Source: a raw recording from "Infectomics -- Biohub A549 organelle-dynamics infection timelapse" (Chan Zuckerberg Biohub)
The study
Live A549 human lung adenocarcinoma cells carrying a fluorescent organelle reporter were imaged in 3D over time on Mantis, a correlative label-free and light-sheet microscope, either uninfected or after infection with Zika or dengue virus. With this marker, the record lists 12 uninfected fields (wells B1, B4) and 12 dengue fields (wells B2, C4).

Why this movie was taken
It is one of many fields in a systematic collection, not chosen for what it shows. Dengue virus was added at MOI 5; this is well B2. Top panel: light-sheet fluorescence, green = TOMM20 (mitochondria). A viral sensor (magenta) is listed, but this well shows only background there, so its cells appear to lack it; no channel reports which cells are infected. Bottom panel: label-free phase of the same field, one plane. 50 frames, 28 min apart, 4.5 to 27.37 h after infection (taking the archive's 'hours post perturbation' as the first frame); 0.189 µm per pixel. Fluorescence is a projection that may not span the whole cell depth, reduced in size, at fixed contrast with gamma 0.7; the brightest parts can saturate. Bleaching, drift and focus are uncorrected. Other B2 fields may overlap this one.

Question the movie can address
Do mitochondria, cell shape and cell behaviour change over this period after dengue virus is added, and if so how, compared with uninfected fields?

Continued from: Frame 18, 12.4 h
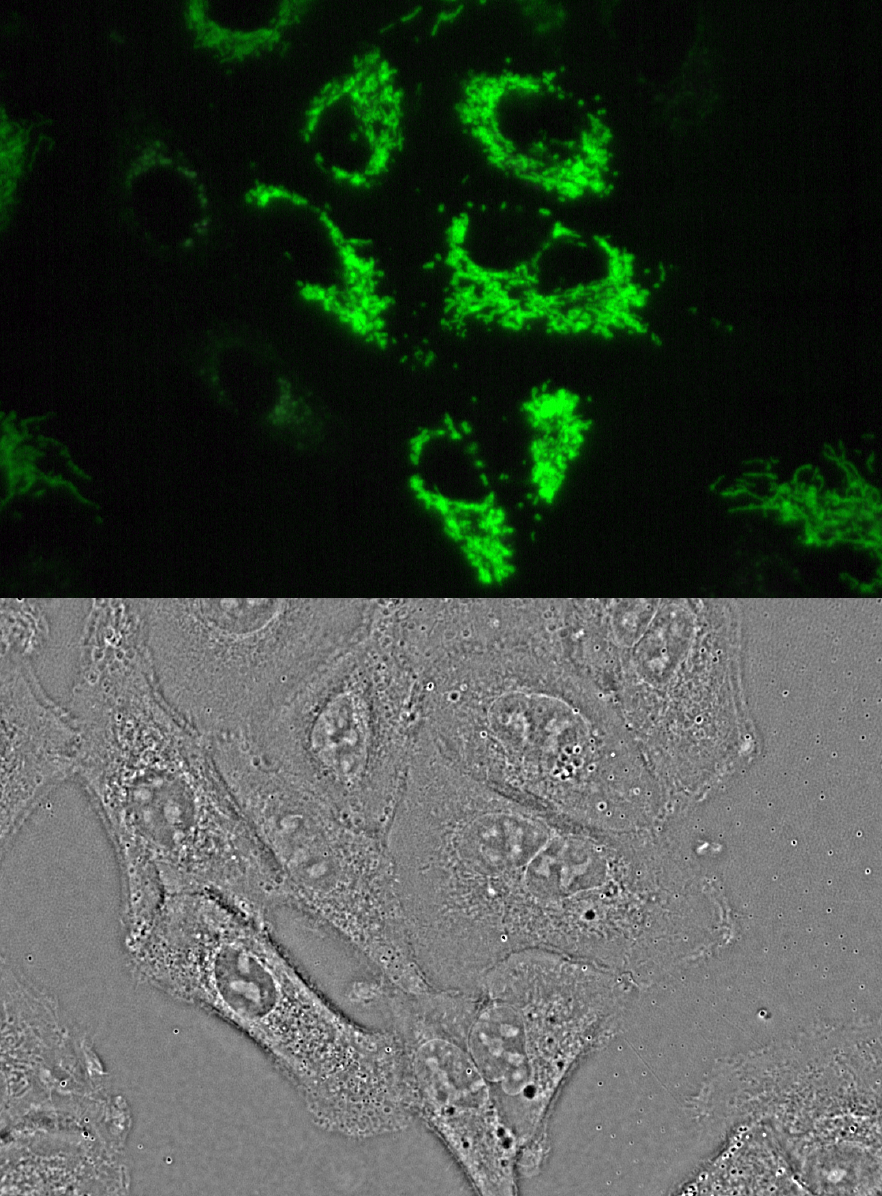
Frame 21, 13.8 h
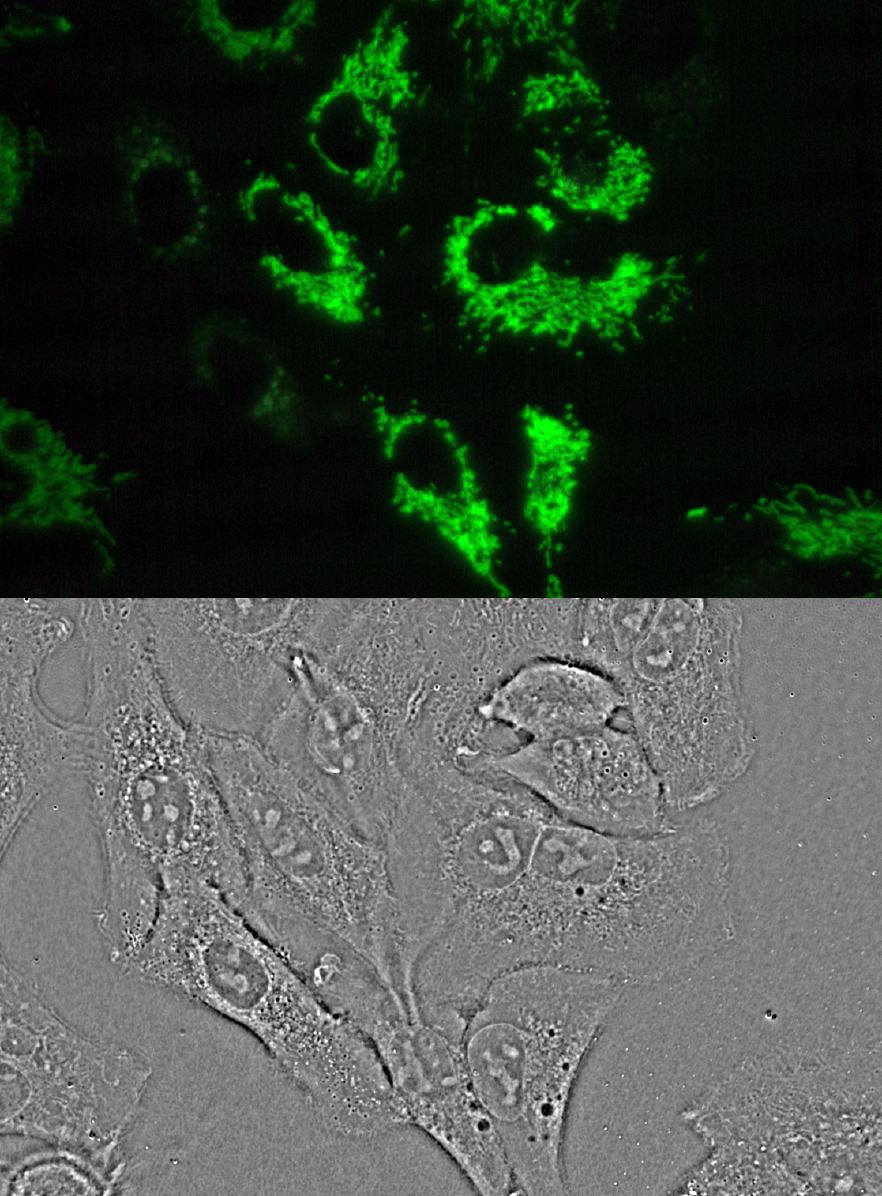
The upper-right cell divides, so proliferation continues almost 14 h after virus was added. At 12.9 h it is still flat, with a nucleus and tubules ringing it; by 13.4 h it is a ball on retraction fibres, its mitochondria scattered as short pieces. By 13.8 h two daughters are re-spreading, each with its own mitochondrial mass, and short tubules are reappearing in the lower one. This repeats the earlier cycle of mitotic fission and recovery, so the ring that nearly closed at 12.4 h may have been late-G2 rearrangement rather than just fluid polarity. Another cell, cut off at the lower-left edge, also rounds with retraction fibres, probably entering mitosis.

The paired nuclei stay pressed together. The mitochondrial strand between them disappears, while tubules run uninterrupted beneath both, strengthening the binucleate reading, although the bright line between the nuclei could be either apposed envelopes or a membrane. Interphase neighbours keep tubules, with no dengue-specific change evident.

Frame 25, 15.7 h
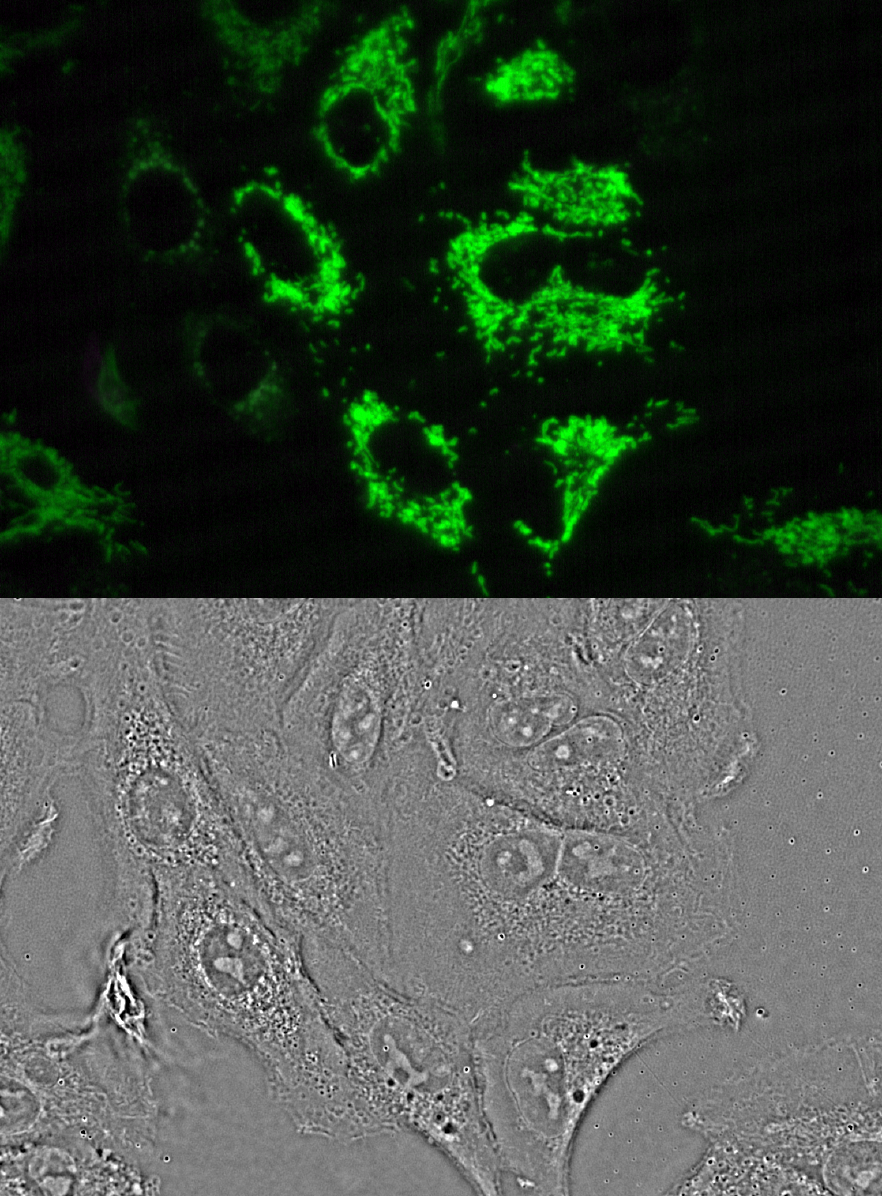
The upper-right daughters complete their return to interphase. By 14.3 h both are flat, with clear nuclei, nucleoli and mitochondria curved around them; by 14.8 h each has gathered its mitochondria on the side away from its sister, while the nuclei draw close. The cell at the lower-left edge blebs at 14.3 h but is flat with a nucleus again by 15.7 h, so that blebbing was probably cytokinetic rather than apoptotic, although division was not followed in full.

In one newest daughter, a ruffling protrusion appears by 15.2 h, while its mitochondria still form a column; by 15.7 h they fan toward it, so here protrusion precedes mitochondrial redistribution.

The paired nuclei still share a continuous mitochondrial band. A strand between them appears at 14.8 h and then withdraws, fitting mobile mitochondria in one binucleate cytoplasm, though a membrane remains possible.

Tubules persist and the dim cells retain their granules, with no evident dengue-specific change. The faint two-channel signal at the left coincides with drifting refractile material, so it is not evidence of infection.

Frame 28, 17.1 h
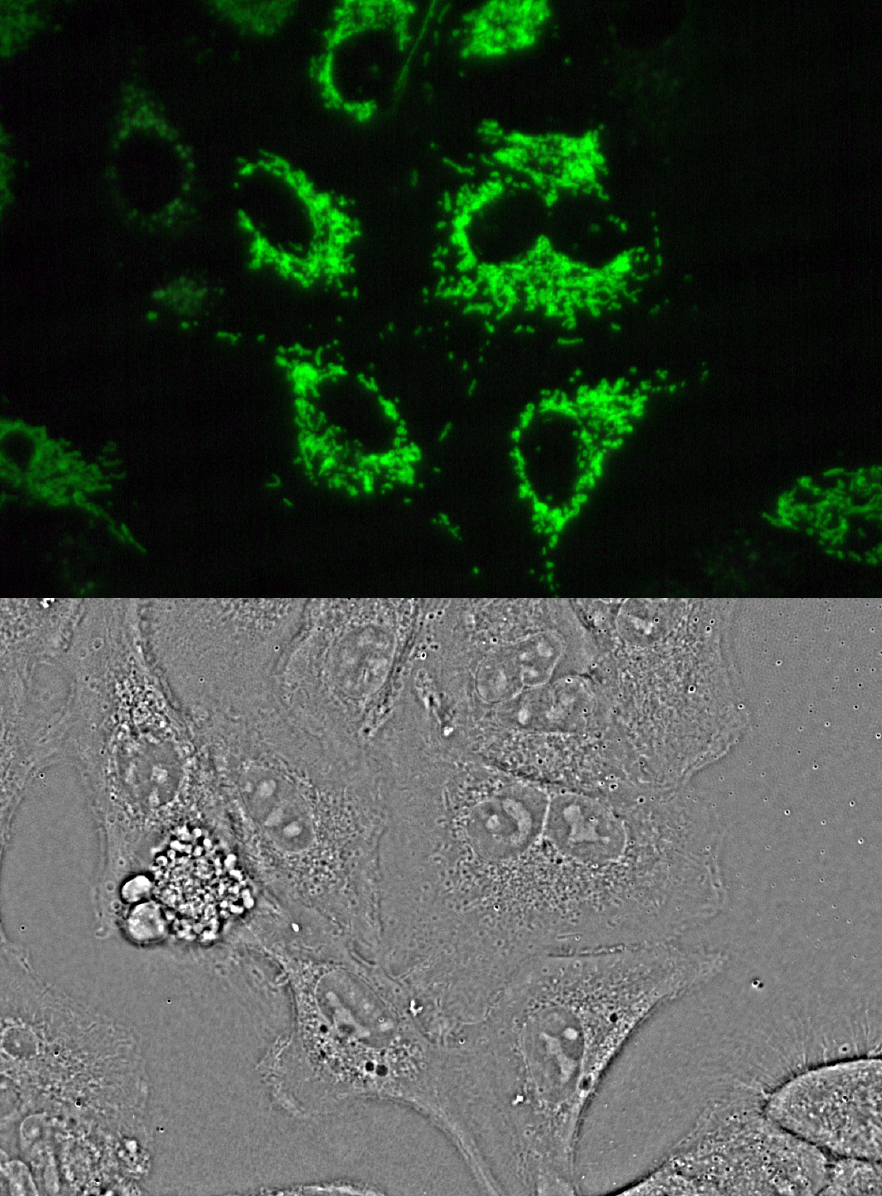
The lower dim, granule-rich daughter collapses, very probably the first death seen in this island. It is still flat with a clear nucleus and nucleoli at 16.2 h, yet by 16.6 h it has contracted into a refractile mass overlying its sister. By 17.1 h it is a compact, lumpy ball with two large blebs, and its faint TOMM20 signal has shrunk to a smudge. Actomyosin contraction and blebbing suggest apoptosis. Mitosis is less likely: earlier mitotic cells were smoother, and this one divided only about 11 h ago. Its sister stays flat, and dengue, light stress or spontaneous death could each explain a single loss.

The adjacent newest daughter advances into the vacated space with a fresh ruffle, trailing a long tail, and its mitochondria spread around the nucleus. The other loses its tip ruffle and closes its mitochondrial ring.

The lower-right cell rounds on retraction fibres, probably entering mitosis. Mitochondria look somewhat shorter in several interphase cells, though focus could contribute.

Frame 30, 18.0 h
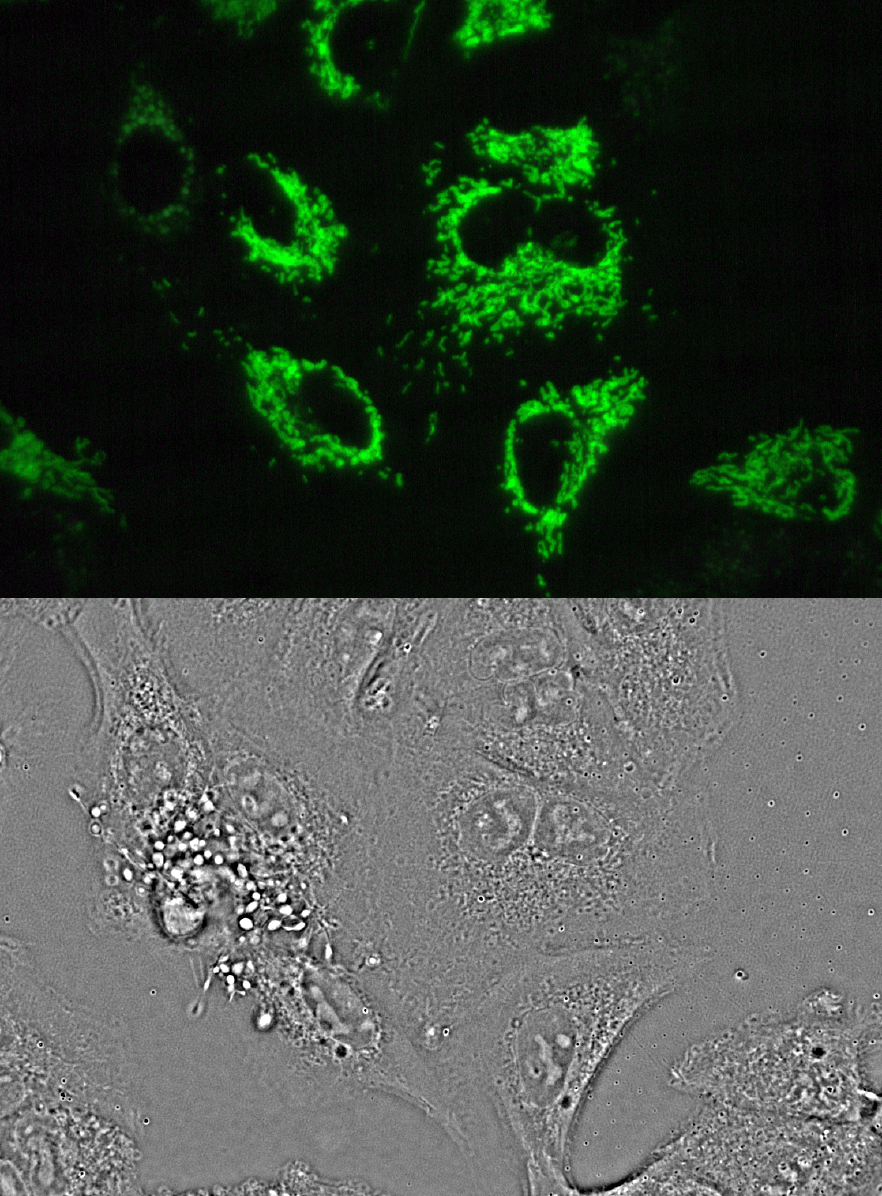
The collapsed dim cell breaks apart, which strengthens the apoptosis reading and rules out mitosis. At 17.6 h its blebbing ball still carries a faint TOMM20 smudge; by 18.0 h that signal is gone, and the cell has become scattered refractile bodies, a few on thin stalks, plus one larger remnant. In other dying cells, caspase-activated actomyosin contraction and membrane protrusions disperse such apoptotic bodies. Fragments overlie the neighbours, but I see no clear engulfment. The sister and the adjacent newest daughter keep their nuclei, although the latter loses its broad ruffle. The trigger remains unknown.

The lower-right cell very probably divides: by 17.6 h it is smaller and compact, with a partner cut off at the field edge, and by 18.0 h it is flat with long mitochondrial tubules. Death and proliferation therefore coexist.

In the probable binucleate cell, a mitochondrial strand spans the gap between the nuclei, then withdraws, while mitochondria extend around the second nucleus and into the lamella. The shortening suspected at 17.1 h does not clearly progress.

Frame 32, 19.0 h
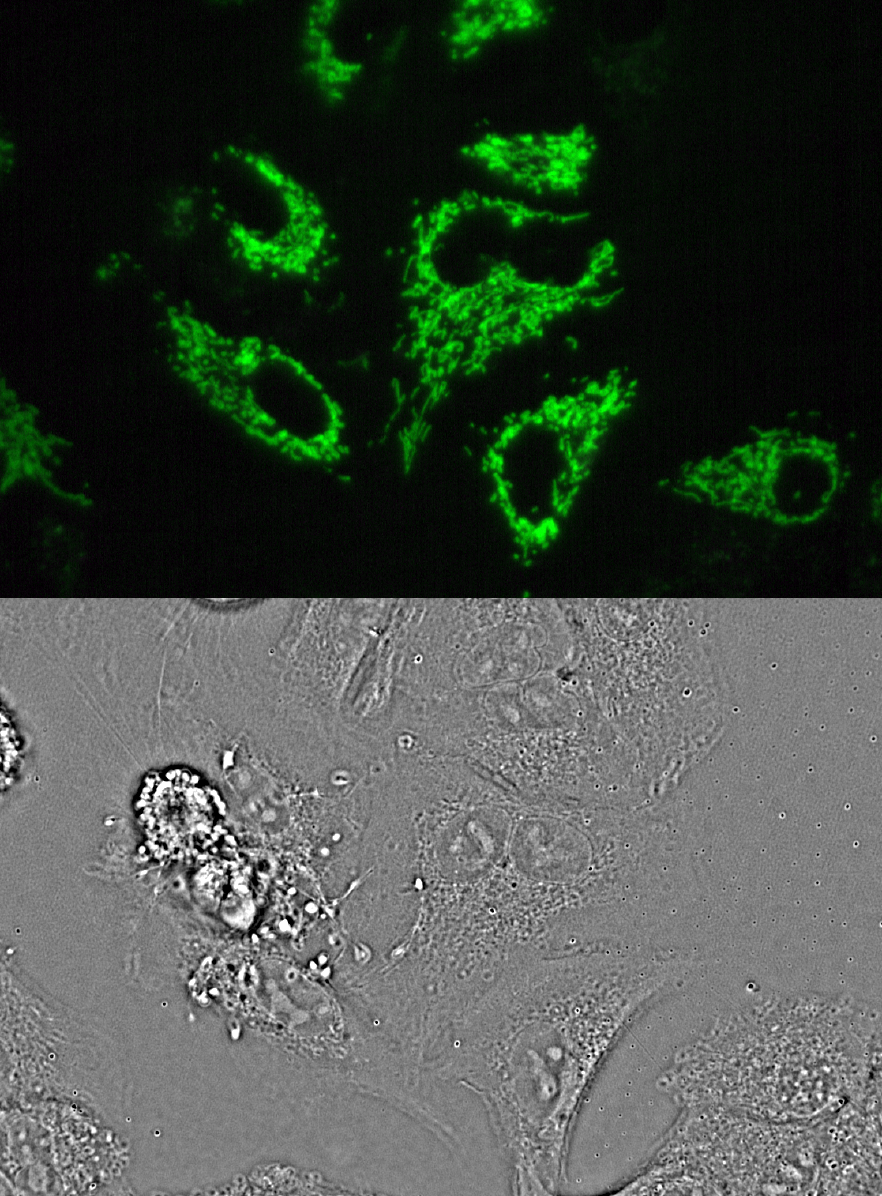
The surviving dim daughter now collapses beside its dead sister's remains, probably becoming the island's second apoptosis. At 18.5 h it still has a nucleus, but its body has narrowed and its outline sharpened; by 19.0 h it is a lumpy, granule-packed ball, leaving long retraction fibres where it had been spread. Its faint TOMM20 ring has shrunk to a smudge. Mitosis also leaves such fibres and remains possible, but the rough surface better matches its sister's collapse. Two sisters failing about 2.5 h apart could reflect shared infection, inherited stress or local damage; nothing here separates these. Another refractile, rounded cell appears at the left field edge, its history unseen.

The adjacent newest daughter keeps its nucleus and spreads mitochondria toward the debris, but engulfment is not evident. In the probable binucleate cell, a mitochondrial strand fully spans the internuclear gap at 18.5 h, then clears, while tubules align into its trailing lower extension. The recently divided lower-right cell wraps mitochondria around its nucleus. Neighbours show no general fragmentation.

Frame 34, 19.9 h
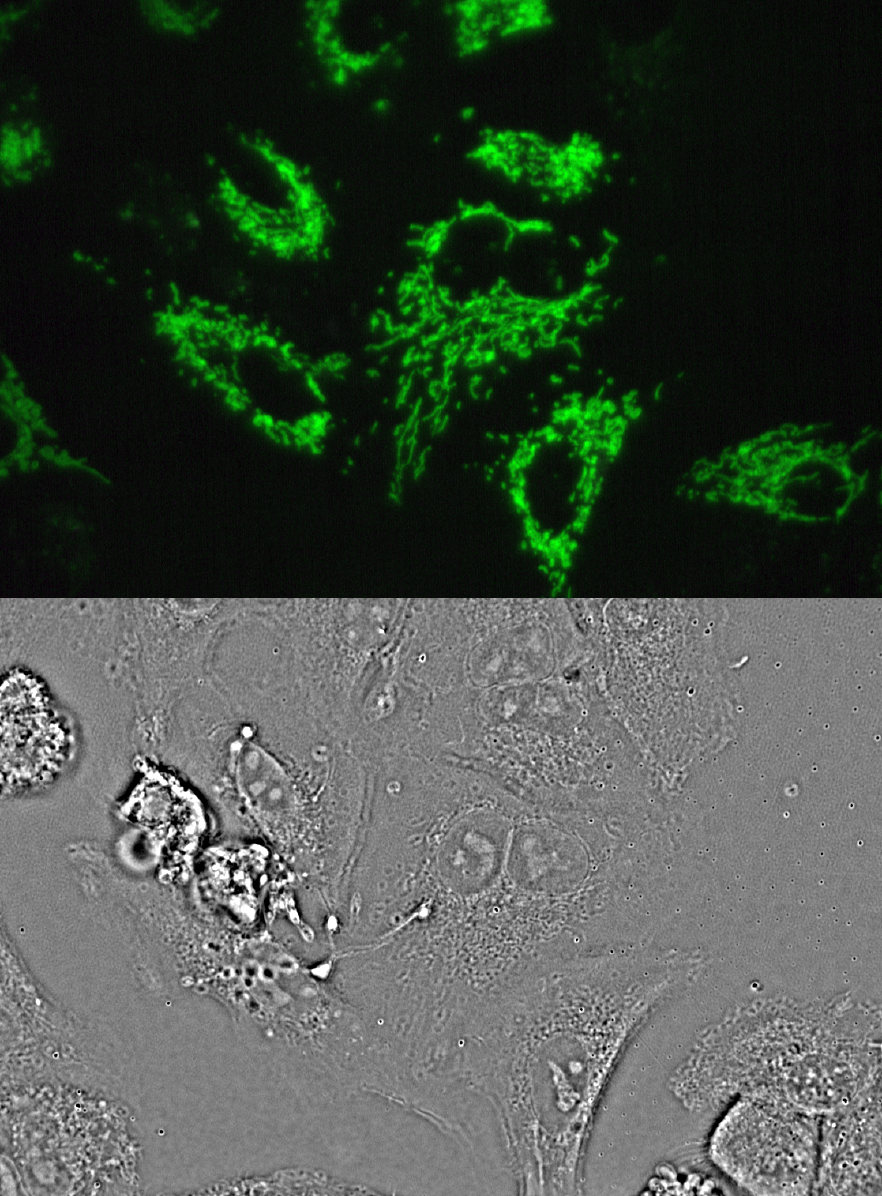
The second dim daughter probably dies as its sister did. It is still a rough, granule-packed ball at 19.4 h, then by 19.9 h becomes an irregular mass with a large smooth bleb. It forms no daughters and does not re-spread, which favours apoptosis over mitosis. The refractile cell at the left edge is equally lumpy, but keeps a compact TOMM20 mass, so its fate is open. At the lower right, a reporter-poor cell abruptly pulls back from the substrate, smooth-edged; the grape-like cluster of blebs beside it could belong to a separate dying cell, mostly outside the field.

The bright cell next to the second dim daughter's ball loses spread cytoplasm on that side, and its nucleus, with nucleoli intact, gains a sharp bright outline by 19.4 h; loss of the neighbour's hold on it could explain this.

The adjacent newest daughter keeps its nucleus and extends a protrusion past the debris. Dark vacuoles stand out near its nucleus, but whether they are macropinosomes or engulfed fragments is unclear.

In the probable binucleate cell, long tubules spread further into the trailing extension, and a mitochondrial strand partly re-enters the internuclear gap. Tubules in the recently divided right-hand cell also look longer, so the shortening suspected at 17.1 h is not general. Death remains local, with its cause unknown.

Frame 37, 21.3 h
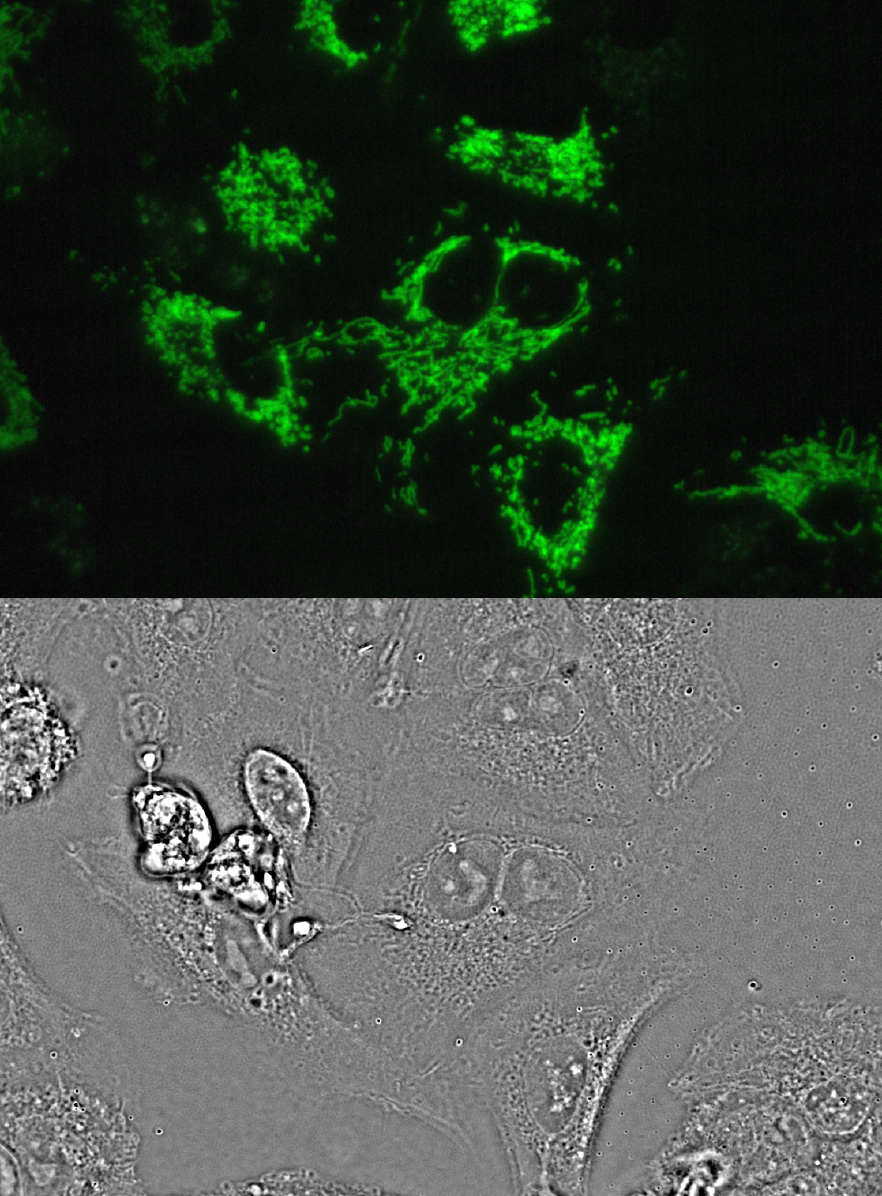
The probable binucleate cell redirects its mitochondrial network. By 20.4 h it sends tubules toward the newest daughter beside the debris, and they reach that cell's mitochondrial margin by 21.3 h; overlap is likelier than joining. The trailing column empties, its end left as a separate tubule cluster by 20.8 h that breaks into shorter pieces by 21.3 h, probably by local fission as the rest is drawn back. The internuclear strand spans the gap from 20.4 through 21.3 h.

The reporter-poor lower-right cell most likely divided: two rounded cells lie together at 20.4 h and flatten by 21.3 h, so its retraction was not death. The blebbing cluster beside it does not re-spread and is a ragged refractile mass at 21.3 h, so a separate cell probably died there, its history unseen. The second dim daughter stays a refractile ball, and the left-edge cell's compact TOMM20 mass fades to puncta and haze, now favouring death there too.

Above the debris, one cell's mitochondrial crescent becomes a disc of short pieces over its nucleus between 20.8 and 21.3 h. Nucleoli and a sharpened nuclear outline persist, so this could be early rounding, mitotic or dying; neither is established.

